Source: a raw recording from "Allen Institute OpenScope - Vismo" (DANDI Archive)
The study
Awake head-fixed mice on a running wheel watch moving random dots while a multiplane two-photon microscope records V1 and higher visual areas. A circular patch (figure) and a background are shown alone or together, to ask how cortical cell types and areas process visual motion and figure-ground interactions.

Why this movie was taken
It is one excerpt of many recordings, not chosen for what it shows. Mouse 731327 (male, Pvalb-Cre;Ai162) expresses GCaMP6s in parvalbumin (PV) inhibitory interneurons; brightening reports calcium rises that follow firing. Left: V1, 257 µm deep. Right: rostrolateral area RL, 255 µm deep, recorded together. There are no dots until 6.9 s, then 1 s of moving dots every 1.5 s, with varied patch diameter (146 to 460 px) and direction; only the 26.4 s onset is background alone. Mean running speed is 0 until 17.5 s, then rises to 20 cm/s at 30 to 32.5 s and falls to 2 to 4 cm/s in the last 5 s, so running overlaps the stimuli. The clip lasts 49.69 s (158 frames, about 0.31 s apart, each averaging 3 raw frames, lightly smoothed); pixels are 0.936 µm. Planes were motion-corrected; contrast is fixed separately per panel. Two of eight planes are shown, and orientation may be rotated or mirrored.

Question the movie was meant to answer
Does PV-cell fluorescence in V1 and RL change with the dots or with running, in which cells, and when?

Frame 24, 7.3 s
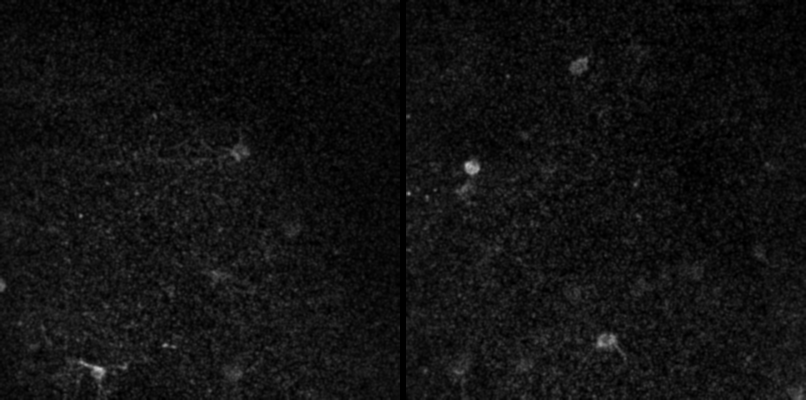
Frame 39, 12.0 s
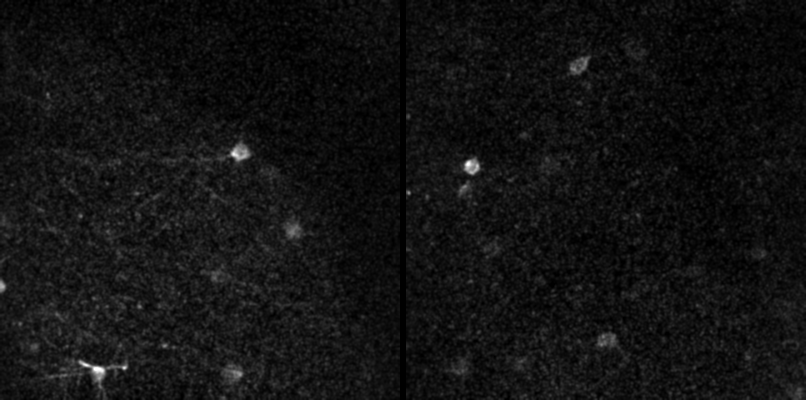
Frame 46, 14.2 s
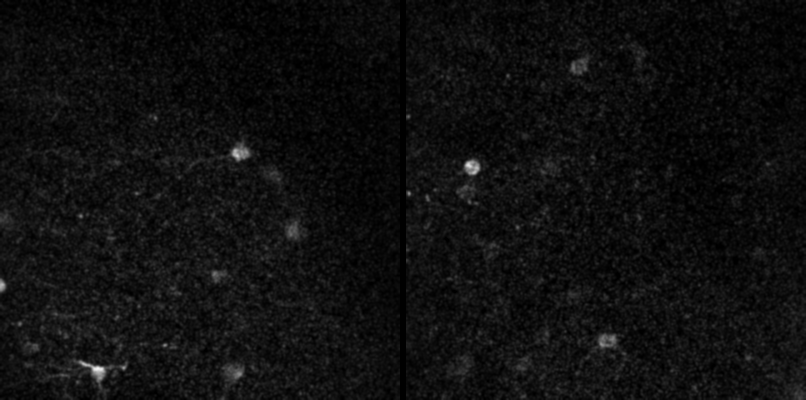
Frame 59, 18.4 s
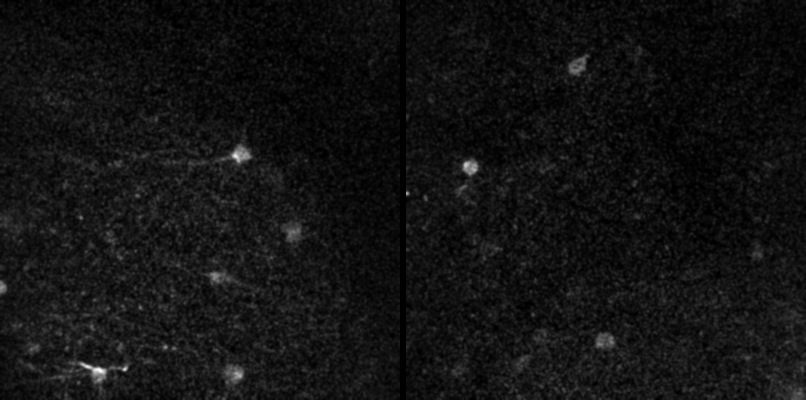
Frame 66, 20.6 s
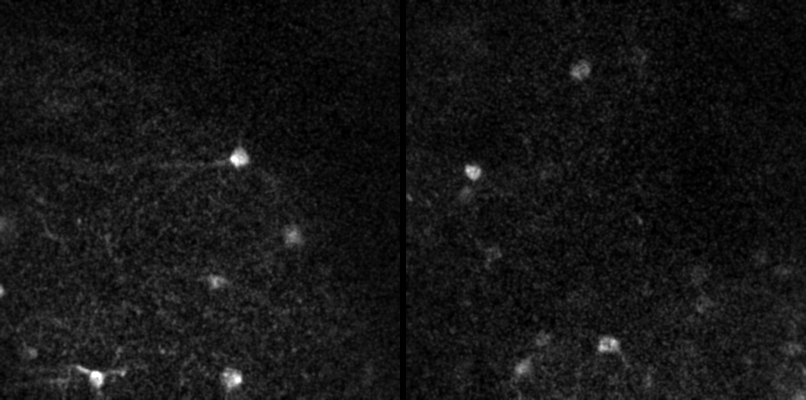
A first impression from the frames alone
V1 PV activity follows background motion and tends to fall when the patch moves alone. Seen and measured in the notes: V1 neuropil rose in 16 of 21 presentations with background dots but in 2 of 8 with a patch alone. It also rose with the single background-alone onset at 26.4 s. Known: PV cells pool local excitation, so they would be expected to respond to local motion. Inference: the patch may miss these receptive fields, or the patch alone may recruit inhibition of PV cells (for example from SOM or other PV cells). The second option would be a figure-ground effect rather than simple retinotopy. Dots-present trials also carry more screen light and dot contrast, and running drifts across trials.

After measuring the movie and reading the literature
V1 inhibitory cells follow background dots, not patch
In one small region of one mouse's visual cortex, inhibitory cells tended to brighten when background dots moved and to fade when only a patch moved; most of that fade looks like the previous response dying away, and part of the diffuse glow between cells appears to be stray screen light.

What cannot be tested comes first: no receptive-field maps and no blank trials during running are in these files, so the cause is inferred. What is seen is a contrast in one V1 field of one mouse.

PV interneurons pool nearby excitation, so a piece of V1 should brighten when motion crosses the visual space it represents. Here neuropil rose in 17 of 20 background-containing trials and 2 of 8 patch-alone trials. All five V1 cells measured lean the same way. The contrast holds with speed and size matched, and when only trials following a background trial are compared (9/13 against 1/6). A stricter drift-and-running model supports neuropil, process cell and round soma but not the other three cells. One of three RL cells also shows it, so it is not cleanly V1-only.

Part of the neuropil rise is probably not calcium. The darkest pixels of both panels step up 6-8 raw units with background dots, drop as they vanish, and scale with dot density in two other movies. I infer stray screen light. With it subtracted the contrast stands at 16/20 against 2/8. Averaging and smoothing cannot create a condition difference; the short excerpt, with eight patch trials, is the greater limit.

The 'fall' mostly needs no inhibition. Six of eight patch trials follow a background trial, and a model with no patch effect plus calcium decay accounts for neuropil and four of five V1 cells. No patch trial in this movie fell below pre-dot grey. But cell (238,155) and RL2 fell more than predicted, grey was measured only at rest, and suppression of a few percent could be missed. In the still movie a few trials dip below grey.

The contrast repeats in one of five other movies, rec_16122167, the same field: 17/21 against 2/7 after light subtraction, with three of five cells significant. Background alone was weak there. In the second V1 field, four movies show no significant neuropil contrast after subtraction, and one leans the other way. There the patch often drives activity beyond the no-patch model, more so when large. This fits a patch that reaches one field's receptive fields and not the other's. Preference for larger stimulated area remains open.

The record names figure-ground processing as its aim, but lists no paper and no PV result. The nearest paper opened, Dipoppa 2018 (PMC5946730), found that cells of all classes prefer larger stimuli when receptive field and stimulus are far apart, which predicts this. Left as new is a random-dot example in one field. The observation is real; its ordinary reading is favoured, suppression is unsupported but not excluded. Dot-locked screen light in neuropil is the practical warning.

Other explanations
1. Active suppression of PV cells by a patch alone (about 10%). For: excess fall of cell (238,155) and RL2 in the main movie; the four 196 px, 180-degree patches average -3.3% in neuropil; cell (215,278) below grey on 4/7 patch trials in rec_16122167, but this cell shows no stimulus contrast there (p=0.54). Against: decay suffices for 4 of 5 V1 cells and neuropil; the excess is absent for cell (238,155) in rec_16122167. Sensitivity is limited: simulated spread is 0.5% for neuropil and 2.4-3.6% for cells, so a smaller suppression would be missed. Suppression of a running-raised baseline is not excluded.

2. Preference for a larger stimulated area, more dots or more luminance, irrespective of position (about 15%). For: background covers more screen; raw V1 neuropil responses rise with dot density in the second field (partly stray light). Not separable without maps.

3. Running, drift or trial history (about 4%). For: three of five V1 cells lose significance in the drift/running GLM. Against: speed-matched and history-matched contrasts remain, and the still movie repeats it.

4. Screen light as the whole cause (about 1%). Against: contrast survives floor subtraction in this field and appears in somata, where the floor is below 1% of brightness. As a partial contributor to raw neuropil it is very likely, and in the second field no significant neuropil contrast is left after subtraction.

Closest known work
Nearest: PMC5946730 (Dipoppa 2018, opened). Mouse V1 Pvalb cells, gratings of varied size, rest and running. Same: running raises Pvalb responses; Pvalb activity tracks pyramidal activity; when stimulus and receptive field are distant, 'cells of all classes preferred larger stimulus sizes', which predicts this contrast. Its authors shielded the imaging chamber against monitor light. Differs: gratings, mapped receptive fields, no moving background with a figure. Left as new: only a one-mouse, one-field example with random-dot background and patch.

PMC5030095 (Pakan 2016, passages opened): locomotion strongly activates PV cells; bears on the running confound.

PMC5289925 (Ranson 2017, passages opened): stable size tuning and locomotion modulation of PV cells; no figure-ground.

PMC7366664 (Sit and Goard 2020, passages opened): full-screen random-dot responses in mouse visual areas; no PV cells in passages read.

PMC5777826 (passages opened): PV/SST/VIP circuit model with size-varying input.

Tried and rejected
Running, drift, patch size and trial history as the whole cause: contrast remains in matched subsets, though the GLM fails for 3 of 5 V1 cells.
Stray light as the whole cause: rejected for this V1 field.
Image motion: registered; shifts up to about 4 px; slow focus change not measured.
Saturation: 0.02% of pixels at ceiling.
Processing: 3-frame averaging and 1 px smoothing blur onset timing but cannot sort trials by condition; fixed contrast clips about 1% of left-panel pixels at the bottom, which can slightly distort the dark floor. Excerpting matters more: 8 patch trials, 50 s, from a far longer recording.
A general V1 rule: not upheld in the second V1 field.
V1-only effect: weakened by RL2.
Literature for a PV figure-ground or surround-only result: searched; no match in the hits.

